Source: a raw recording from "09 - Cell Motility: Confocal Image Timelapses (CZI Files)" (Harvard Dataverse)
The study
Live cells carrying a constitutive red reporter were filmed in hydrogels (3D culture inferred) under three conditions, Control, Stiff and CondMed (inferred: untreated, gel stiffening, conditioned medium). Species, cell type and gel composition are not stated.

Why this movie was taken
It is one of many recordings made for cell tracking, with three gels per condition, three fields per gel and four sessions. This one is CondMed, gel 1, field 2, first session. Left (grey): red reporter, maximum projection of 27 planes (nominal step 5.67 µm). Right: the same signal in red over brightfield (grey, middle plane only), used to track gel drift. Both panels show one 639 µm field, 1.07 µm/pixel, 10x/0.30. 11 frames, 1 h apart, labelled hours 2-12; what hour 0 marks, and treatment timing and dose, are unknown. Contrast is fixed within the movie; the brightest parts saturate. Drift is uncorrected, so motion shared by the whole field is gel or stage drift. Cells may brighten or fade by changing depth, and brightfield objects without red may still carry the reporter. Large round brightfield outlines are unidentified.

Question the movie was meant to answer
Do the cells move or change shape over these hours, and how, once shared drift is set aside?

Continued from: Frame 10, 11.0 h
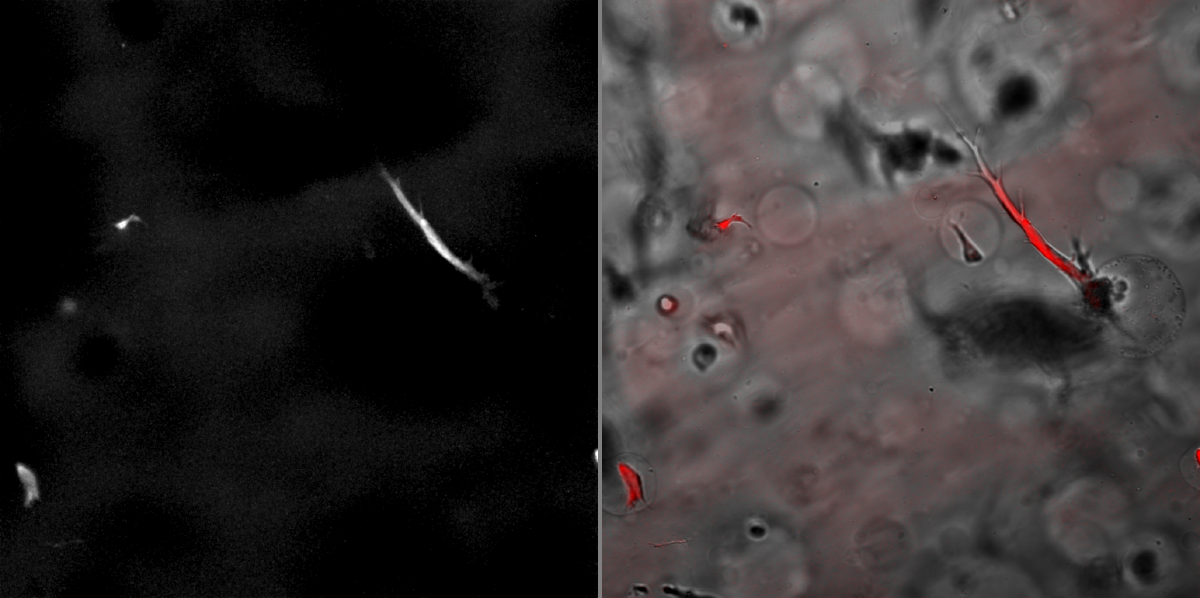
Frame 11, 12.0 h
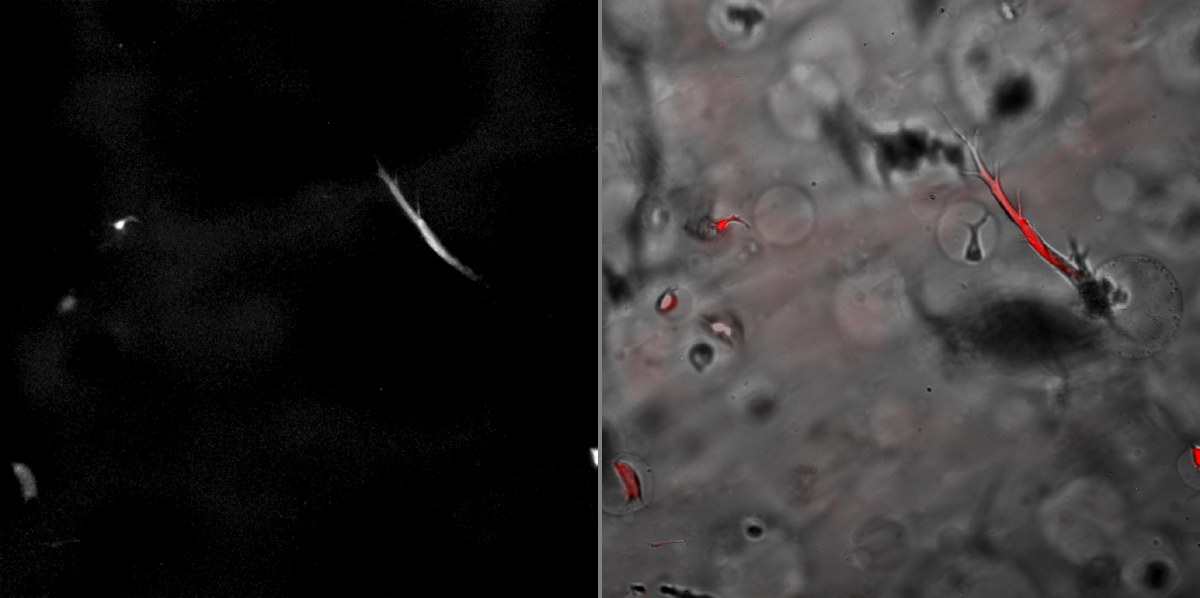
The formerly compact cell has remodelled its extension from a single taper into a Y with two arms. Its flared foot stays within a few micrometres of its earlier place after the leftward drift is removed, and the whole cell is roughly 45-50 µm long. The stalk now stands more upright and spans the round outline's interior in projection. The cell probably split its leading protrusion to probe two directions while holding the foot, although one arm could be the old tip and the other a new branch. Its reporter is now undetectable while its outline remains clear, so fading does not mean it has left.

The round object left of centre protrudes again: it elongates and sends out a short, hooked lobe on the same side as at 9 h, so it is probably a living cell making repeated, short-lived protrusions.

The large cell's shaft remains anchored. Reporter disappears from its terminal fan, yet defocused dark lobes persist in brightfield, and the opposite tip gains no clear reach. The background haze drops this hour, so field-wide dimming adds to the drift in depth. The wedge-shaped cell keeps almost the same brightfield outline and place; only its reporter-lit part shrinks, from the lower end. The upper slender cell and the round object hold their brightness, so the dimming is not uniform.

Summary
The compact cell moves by cycling protrusion, grip and contraction. It travelled fastest from 3 to 5 h, as a nearly round, probably amoeboid-like body. It spread at 6 h, collapsed onto one foot by 7 h, re-spread by 8-9 h, contracted toward its lower end by 10 h, then regrew an extension that was Y-shaped at 12 h. From the first frame it stayed within or against one round outline about 70 µm wide, in projection.

The large cell stayed anchored. The lit part of its process gained about 100 µm at one end, at roughly 10-15 µm per hour from 2 to 11 h, while the side branch and terminal fan went dark. Brightfield shows the same process, branch and fan lobes still in place. Focus changed along the cell in the same order: the newly lit end sharpened and the darkened end gained bright, defocused edges. The likeliest reading is a tilted cell carried through the imaged depth by gel drift, not a body moving along its process. The wedge-shaped cell lengthened, broadened and drew in one corner by 5 h, then mostly kept its outline. A round object protruded at 9 h and again at 12 h.

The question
Yes, for some cells: the movie answers partly. Allowing for roughly 35 µm of shared leftward drift, the compact cell moved independently, most clearly at 4 and 5 h. Its summed path exceeds 100 µm, but its net displacement is only about 35 µm, so it mostly wandered within the round outline. Its shape changes are clear at 6, 7, 8, 10, 11 and 12 h. The wedge-shaped cell changed shape without travelling, and the round object made two short-lived protrusions. The large cell's changing reporter pattern is not good evidence of migration. Drift in depth, hourly sampling and few cells limit the mechanism. Nothing here can be attributed to conditioned medium: comparison fields were used only to judge imaging, and cell behaviour was not compared between conditions.

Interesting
1. Reporter brightness here reads depth more than cell state. The compact cell, the fan and the slender cell at the field's edge lose reporter while their brightfield forms persist; the upper slender cell, the round object and the process tip gain it. Another field of this gel shows similar gains and losses as focus changes, and so does a Stiff field with a large focus change. Fields with smaller focus changes (Control, another CondMed gel and another Stiff gel) keep their reporter far better. Confidence is fairly high, although the nominal stack should be deep enough to hold these cells, so the effective range may be narrower than stated. Per-plane stacks and embedded beads would settle it, and would show whether any cytoplasm also moved within the large cell.

2. Several cells sit inside or against round outlines from the start: the compact cell, the wedge-shaped cell and the large cell's fan. The outlines may be cavities or soft inclusions that confine or guide cells. The compact cell repeatedly sets its foot at the rim, then follows the boundary or reaches across the interior. The association is clear in projection, but contact is uncertain. Fluorescently labelled gel, dextran filling and z-sections would test this.

3. The compact cell alternates between round and spread forms several times in ten hours, returning to a foot near the same rim. It may be repeatedly testing a space it cannot leave, or lack enough adhesion to hold a second contact. Confidence is low from one cell. Adhesion and actin reporters at minute intervals, with a myosin inhibitor, would separate these.

